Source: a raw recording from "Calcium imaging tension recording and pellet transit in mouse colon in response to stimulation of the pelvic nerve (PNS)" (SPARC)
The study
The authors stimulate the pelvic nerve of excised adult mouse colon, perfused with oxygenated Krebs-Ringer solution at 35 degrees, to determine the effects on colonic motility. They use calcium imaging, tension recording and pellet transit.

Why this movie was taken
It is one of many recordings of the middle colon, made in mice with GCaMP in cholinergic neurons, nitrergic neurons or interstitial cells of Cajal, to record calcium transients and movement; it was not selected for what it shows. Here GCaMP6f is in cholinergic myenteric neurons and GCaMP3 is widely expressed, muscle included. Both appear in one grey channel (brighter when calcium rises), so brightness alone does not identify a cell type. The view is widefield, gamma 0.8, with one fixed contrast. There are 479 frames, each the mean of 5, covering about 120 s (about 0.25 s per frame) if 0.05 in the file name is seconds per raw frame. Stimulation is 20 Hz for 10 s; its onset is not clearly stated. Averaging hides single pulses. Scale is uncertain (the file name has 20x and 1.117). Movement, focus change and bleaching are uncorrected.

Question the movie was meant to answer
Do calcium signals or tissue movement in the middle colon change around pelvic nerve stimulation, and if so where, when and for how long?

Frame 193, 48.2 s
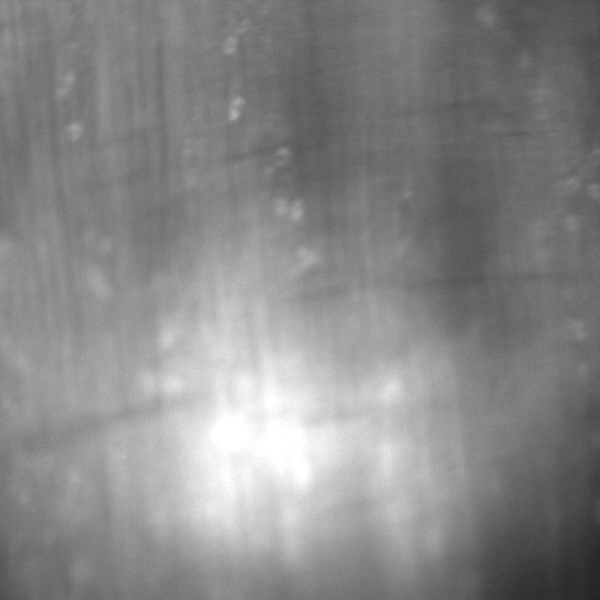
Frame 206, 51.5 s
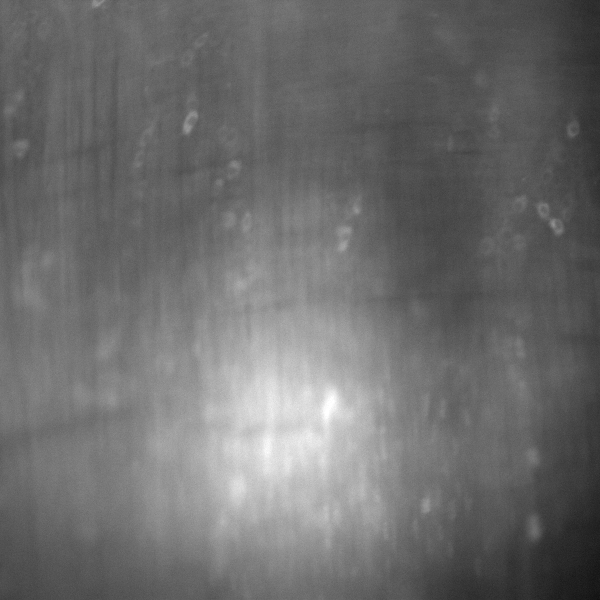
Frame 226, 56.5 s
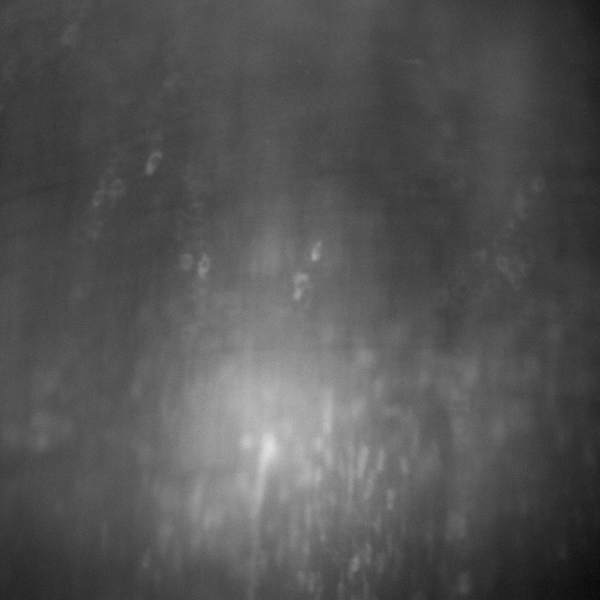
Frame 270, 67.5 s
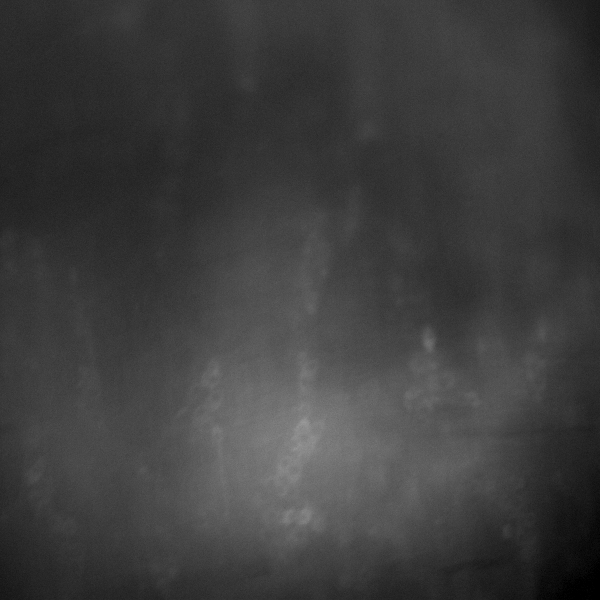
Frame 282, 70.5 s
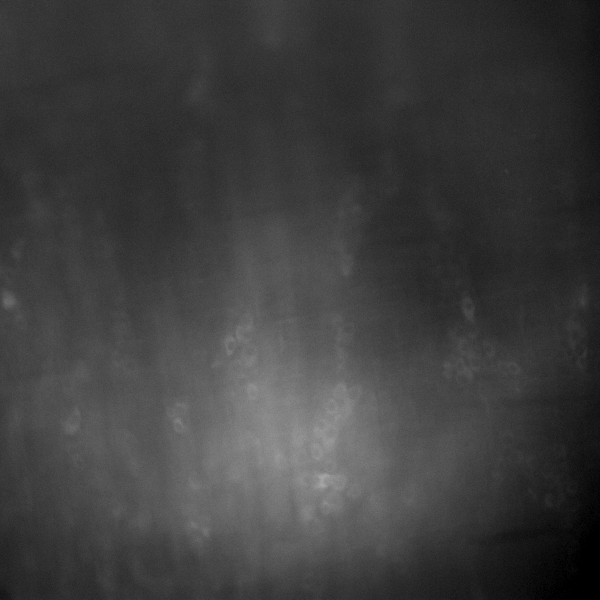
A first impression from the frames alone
Field-wide pulses slow progressively as the contraction decays. Seen: the whole field brightens and dims together, every 0.75 s near 48 s, about once a second near 50 to 56 s, and every 1.2 to 1.4 s by 59 to 67 s, with shrinking peaks. Left and right are in step, unlike the travelling resting waves. Established: motor complexes in other work have about 2 Hz synchronous neuronal firing. Inference: a myenteric burst generator could be running down. At four frames a second, a faster rhythm that changes frequency could alias into an apparent slowing, so true frequencies are uncertain.

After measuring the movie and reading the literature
Gut muscle pulses slow as a contraction fades
In four recordings of mouse colon, the gut wall brightens in near-synchronous calcium-indicator pulses during a large contraction, and in three of the four (less securely in the fourth) the pulses clearly become more widely spaced before they stop, as one published electrical recording of colon muscle had already shown.

What could not be tested comes first: no drugs, no single-neuron traces, no unaveraged file, no measured focal depth and no stimulus marker. Cause and mechanism are therefore inferred.

During the first large contraction the colon wall carries a train of brief brightness pulses. It starts near 33.6 s, pauses at 39-42 s and fades by about 70 s. In the main movie the median interval lengthens from 0.79 to 0.84 to 1.23 s. The trend survives every peak threshold and filter tried (rho 0.56-0.61). It is irregular, with early long gaps and a partial recovery to 0.77 Hz at 68 s. Timing is shared across the field to about 0.03 s, although sides differ in pulse size. The 'shrinking peaks' belong mainly to the falling background: pulse size has no significant trend in any of four movies. Nor can I claim that size is kept, because the last pulses are small in 0603 and 0607, and averaging alone would make slower pulses look larger.

The train appears in all four movies with broad muscle label. Slowing is robust in three (main, 0603, 0606). In 0607 it appears when larger pulses are counted (rho 0.8) and not when small peaks are included (rho 0.14-0.29). The nitrergic and Kit movies show no fast train, but they lack the label and so cannot say whether the muscle pulsed.

Could processing have made it? Jittered constant trains sampled the same way reach rho 0.33-0.45 at the 99th percentile. An upward-drifting fast train imitates slowing more weakly, but most of its amplitude would be lost, and late pulses are resolved frame by frame. The early rate may still be too low. Flow correction leaves the pulses, and motion explains at most 20% in three movies tested. Locally normalised sharpness does fall with brightness in four of four, so some focus change is possible; absolute contrast rises instead, which is against simple defocus.

The best account is the known motor complex: myenteric bursts near 2 Hz drive muscle pulses, and the rate falls as the event ends. Missed bursts, or a return to a roughly 0.9 Hz inhibitory rhythm, remain open.

The nearest paper opened, PMC8355373, already notes a decrease in frequency of synchronous colon muscle activity in a caption. The probable source paper, PMC11937701, shows muscle calcium peaks and about 2 Hz neuronal oscillations; I found no slowing in the passages read. What is left is a calcium-indicator example of a known feature, repeated across recordings: modest interest.

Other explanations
1. Aliasing or averaging: under 5% for the late slowing; early rate uncertain. Decisive test, the unaveraged 20 Hz file, is not available here.
2. Movement or focus, about 7%. In-plane motion terms explain 4-20% in main, 0603 and 0606, against 65-77% in nNOS, so the test can detect motion (0607 not flow-tested). AGAINST my reading: locally normalised sharpness falls when brightness rises in 4 of 4 (r -0.26 to -0.46), as defocus or added diffuse light would give. For it: absolute fine contrast rises with brightness (r 0.10-0.68), and globally normalised sharpness explains 2-9%. True z was not measured.
3. Muscle following alternate bursts, 10-15%. A step model beats a line in 0606 (ratio 2.13) and marginally in 0607 (1.41); a line wins in 0603 and marginally in main; no size alternation.
4. Hand-over to a slower inhibitory rhythm (IJPs in atropine 0.9 Hz; resting nitrergic neurons 0.83 Hz), 10-15%. Main's late 0.61-0.77 Hz is near enough not to exclude it. Needs drugs.
5. ICC rhythm, about 5%: the one Kit movie shows about 0.25 Hz only.
Rivals 3 and 4 are variants within the motor complex and overlap the main explanation, so the figures do not sum to 100%.

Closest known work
Nearest: PMC8355373 (opened in part). Fig. 2 caption, mouse colon muscle recordings: about 2 Hz synchronous junction potentials whose cross-correlation period 'increases with time, which is consistent with the decrease in frequency estimates'. Same: synchronous slowing pulses in colon muscle during a motor event. Different: electrical, fluid-evoked, stated for example plots over 1-2.8 Hz. Left as new: the same slowing in calcium-indicator light, in 3 of 4 movies robustly, down to about 0.6-0.8 Hz in main.
PMC11937701 (opened in part): same preparation, mean frequencies only in passages read.
PMC7418536 (opened by keyword): 1.9 Hz viscerofugal bursts aligned with muscle oscillations; no slowing found in passages read.
PMC4639702 (opened by keyword): slow decline of neural and glial calcium level in evoked complexes, not of rhythm.
Not reached: Spencer 2018 and Bywater 1989, cited by these papers; either may report the slowing.

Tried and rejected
- 'The rhythm ends by losing rate, not pulse size' was my first wording and is withdrawn. The last pulses are small in 0603 (0.05, 0.03), 0607's last five have median 0.036 against 0.083 before, and its absolute size falls 9.1 to 1.9. A simulated chirp with constant true size already gives a late/early size ratio of 1.33-1.58, so averaging and indicator kinetics can explain growth such as main's.
- Stripe-direction contrast to assign the layer: |r| at most 0.19 in the three broad-label movies tested.
- Coarse phase-correlation speed, including its nNOS comparison: too rough, high resting value. One earlier script failed.
- Frequency halving as a general rule.
- Later bursts near 100-118 s: about 1.0 s intervals in main, 0.75-1.0 s in 0606, no slowing noticed, few pulses. This limits the claim to the first large contraction.

